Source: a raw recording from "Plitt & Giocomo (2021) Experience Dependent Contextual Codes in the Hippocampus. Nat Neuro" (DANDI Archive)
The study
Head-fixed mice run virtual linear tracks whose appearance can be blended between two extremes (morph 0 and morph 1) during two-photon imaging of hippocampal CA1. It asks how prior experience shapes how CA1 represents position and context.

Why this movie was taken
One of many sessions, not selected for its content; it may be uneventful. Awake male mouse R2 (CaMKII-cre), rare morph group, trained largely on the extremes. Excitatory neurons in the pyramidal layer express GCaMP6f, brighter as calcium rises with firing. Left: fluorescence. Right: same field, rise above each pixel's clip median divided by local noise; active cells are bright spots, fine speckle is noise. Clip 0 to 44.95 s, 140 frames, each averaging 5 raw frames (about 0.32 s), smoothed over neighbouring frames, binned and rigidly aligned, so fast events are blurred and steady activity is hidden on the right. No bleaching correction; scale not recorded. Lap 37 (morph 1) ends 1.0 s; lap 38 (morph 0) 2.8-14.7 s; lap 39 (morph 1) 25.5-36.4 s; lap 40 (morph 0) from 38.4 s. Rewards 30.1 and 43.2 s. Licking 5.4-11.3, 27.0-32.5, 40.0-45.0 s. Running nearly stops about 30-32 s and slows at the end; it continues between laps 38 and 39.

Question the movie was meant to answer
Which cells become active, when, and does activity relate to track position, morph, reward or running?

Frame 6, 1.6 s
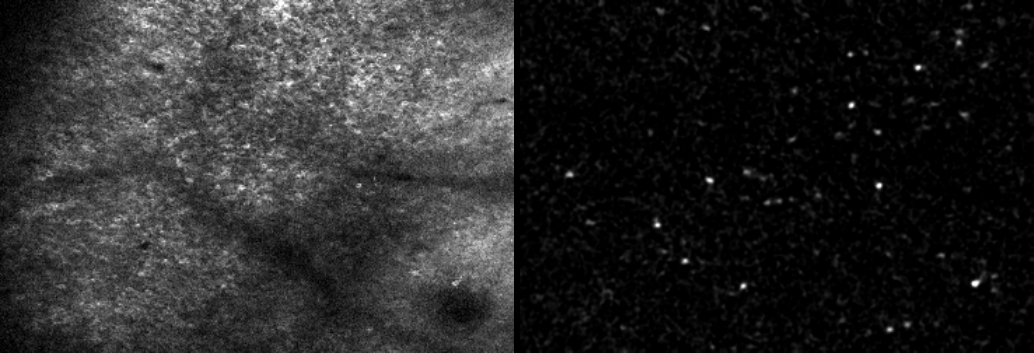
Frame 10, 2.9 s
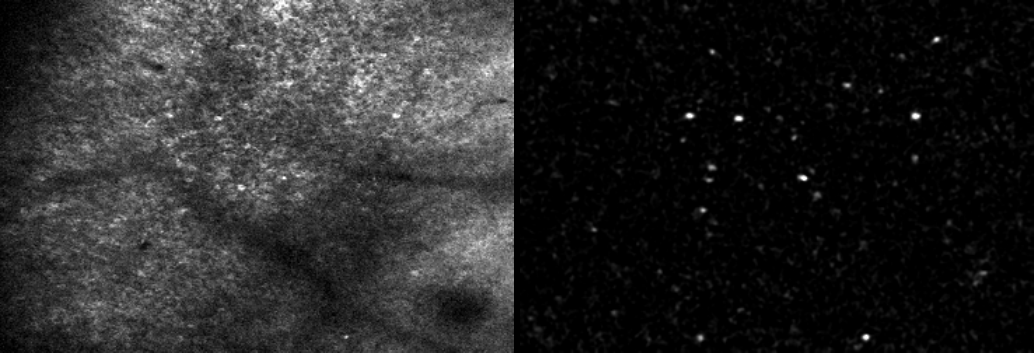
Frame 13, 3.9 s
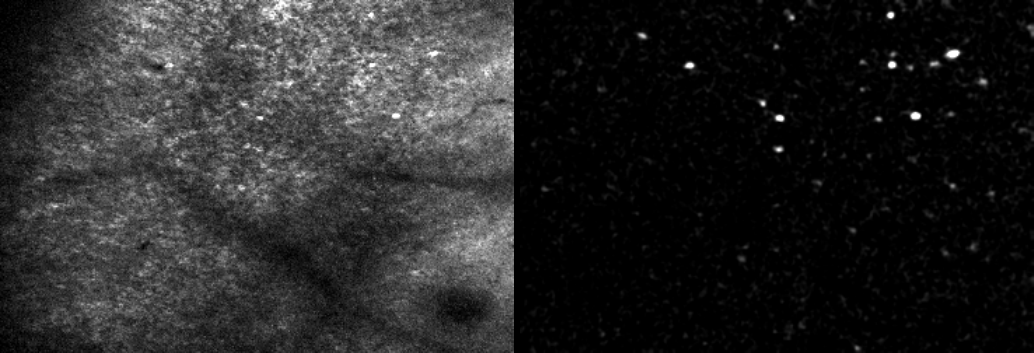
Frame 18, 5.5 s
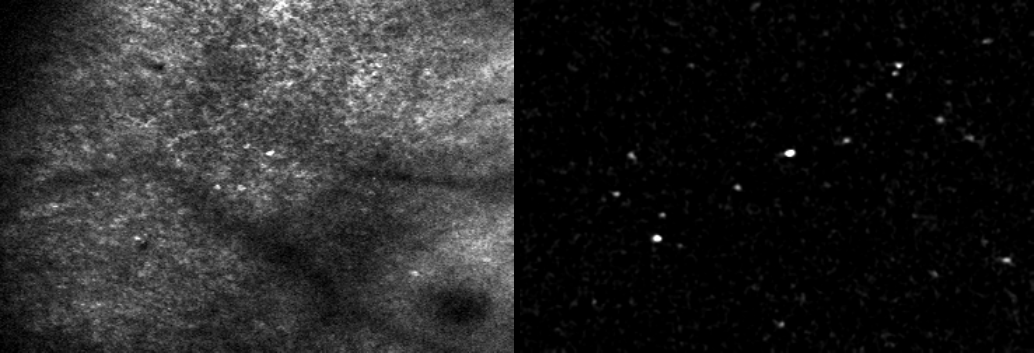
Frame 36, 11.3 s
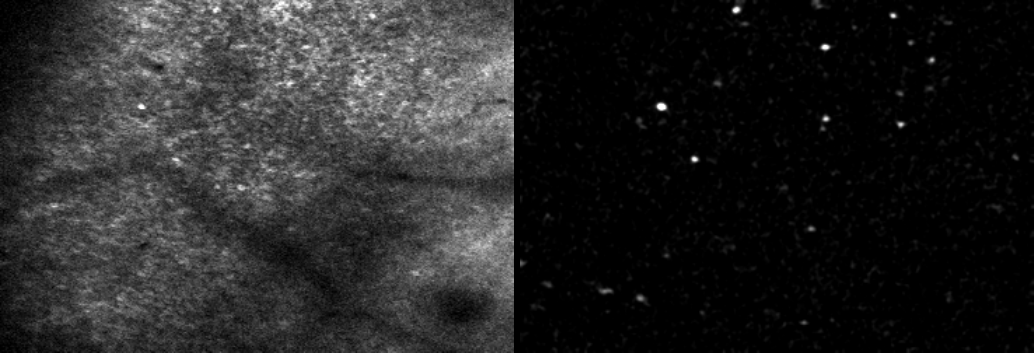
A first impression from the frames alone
Some gap cells separate the gaps for over a second, and past lap, coming lap and outcome are confounded. Frames: many cells active at 1.6 s reappear in the same places at 37.2 s. A subset, including the brightest cell at 2.3 s, is not evident at 16.2-16.5 s, a similar delay after lap 38, while other gap cells are shared by all three gaps. The gap-specific signal therefore lasts beyond the first half second described in the summary. Inference: this could be a lingering memory of the morph 1 lap just left. However, the first and third gaps also both precede a morph 0 lap and are both short, and the second follows a lap with no reward. Expectation of the next track, reward outcome and gap type all remain possible.

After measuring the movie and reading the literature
Brain cells briefly echo the track just left
In three of five recordings that could show a difference, the hippocampal cells active in the first second after a virtual track ends depended on which track was just left; two of these rule out the coming track as the cause, one recording had no clear test of this, and one disagreed.

What limits the result comes first. The source paper could not be opened. Whole-session decoding could not be run, so each movie offers a single pair of gaps after the same track. One frequent-morph movie contradicts the reading, and in one supporting movie leftover calcium cannot be excluded.

The first reader saw cells active in the gap after one morph 1 lap return after the next, some being missing after the morph 0 lap between. The pixels bear this out. Of 29 cells active at 1.6 s, 18 are active at 37.2 s (1.7 expected). Of 31 cells strong in both gaps, 14 are absent from the middle gap at matched times; the mirror comparisons, which measure simple unreliability, give 1 of 16 and 1 of 15. The named cell never rises above noise in gap 2.

The reader compared different delays. Realigned, gaps after morph 1 correlate 0.76 at +0.7 s, against 0.16-0.17 with the gap after morph 0; at +1.6 s it is 0.68 against about 0.54. The difference shrinks but is still above zero at 2.1 s. Lasting over a second is therefore right; smoothing leaves timing uncertain by about 0.3-0.6 s.

The reader rightly called the causes confounded. Two other rare-morph movies separate them. In another session of this mouse, gaps with the same previous but different next track correlate 0.58, and gaps with the same next track, both after rewarded laps, 0.13; in mouse R4, 0.58 against 0.02-0.04. Absent cells number 10 of 16 and 9 of 14. A second R4 movie shows a similar split but confounds previous with next. Frequent-morph mouse F5 goes against (-0.08 for the same nominal previous track, 0.55 for different), with few cells; F2 offers no contrast.

Cells silent at every lap end keep the split in both sessions of this mouse but not in R4, where only a few such cells were active. Merging onto a common pattern is complete by 1.5 s in one movie, partial in this one and not shown in R4. In that one movie, late activity is most alike for gaps leading to the same track, so late expectation stays open.

Seen: early dependence on the track left, in two rare-morph mice. Untested: whether it is memory, self-motion carrying the old map onward, or cues lingering on the display. Retrospective signals strongest early and fading are established for splitter cells (PMC9829411). What is left as new is the setting and the time course: an ordinary kind of result in a new place, worth a whole-session test.

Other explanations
NEXT TRACK, early gap (about 8%): predicts other5 gaps 2 and 3 alike; r is 0.13 against 0.58. For the late gap it is live: at +1.6-1.8 s that pair is the most alike (0.53).
REWARD OUTCOME (about 7%): the dissimilar gaps in other5 and other3 both follow rewarded laps. First-gap outcomes precede every clip, and outcome could fit other4.
GAP LENGTH / TIME-OUT (<5%): split persists with all gaps 1.9-2.6 s.
SPEED (about 5%): main gaps all begin at 53-64 cm/s (record); frame-wise matching could not be run.
CALCIUM DECAY OR SMOOTHING ONLY (about 5% for main and other5): against, checks. Cannot be excluded for other3.
TRACK CUES STILL VISIBLE, OR THE OLD MAP RUN ON BY SELF-MOTION (about 40%, inside 'track just left'): not separable; the gap display is undocumented here.
BRIGHTNESS OR MOTION ARTEFACT (<3%): no consistent brightness step at lap end; 0 px shift; non-cell controls near 0 in main and other5. In other3 the non-cell same-previous control is 0.14, small beside 0.58.

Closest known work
Nearest: PMC9829411 (opened), eLife review of splitter cells. Same: hippocampal ensembles on a shared segment or during a delay carry where the animal came from, without memory demand, strongest early and fading. Differs: physical mazes and trajectories. Left as new: only the setting (gaps between virtual tracks) and the cell-by-cell time course over 1-2 s in 2 mice.
PMC11978360 (opened): CA1 in gerbils (virtual maze pauses) and rats carries previous-trial information in sparse brief events spread over 20-60 s. Differs: electrophysiology, weak sparse signal, not a strong early sequence.
PMC5575492 (opened): model and re-analysis of map flickering for seconds after a cue switch. Differs: CA3, two competing maps.
PMC13228374 (opened): light and dark CA1 maps differ; blocks, not gaps.
PMC9452297 (opened): virtual tracks with 5 s intervals; no gap analysis in the passages read.
PMC7229120 (search abstract only): stable trajectory splitters in mice.

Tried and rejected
Drift or refocus as the cause (0 px shift and non-cell controls). Light change at lap end. Threshold dependence (5, 6, 8 and binarised agree). Plain cell unreliability: mirror controls. My own earlier claims, withdrawn: that in main the intervals merge from +1.5 s (separate intervals overlap in a check, but the paired difference stays above zero); that merging is general; that other2 supports previous over next (confounded). Every gap cell being specific: 13 of 24 newly active ones are shared.
EXCERPTING AND AVERAGING: 5-frame averages with neighbour smoothing blur time by about 0.3-0.6 s and can bleed lap-end activity into the first +0.3 s, but not create a cell-specific difference at +0.7 s in quiet ROIs. Median subtraction within the clip hides steady activity. The excerpt leaves one same-previous pair per movie. Display clipping touches the named cell only in amplitude.

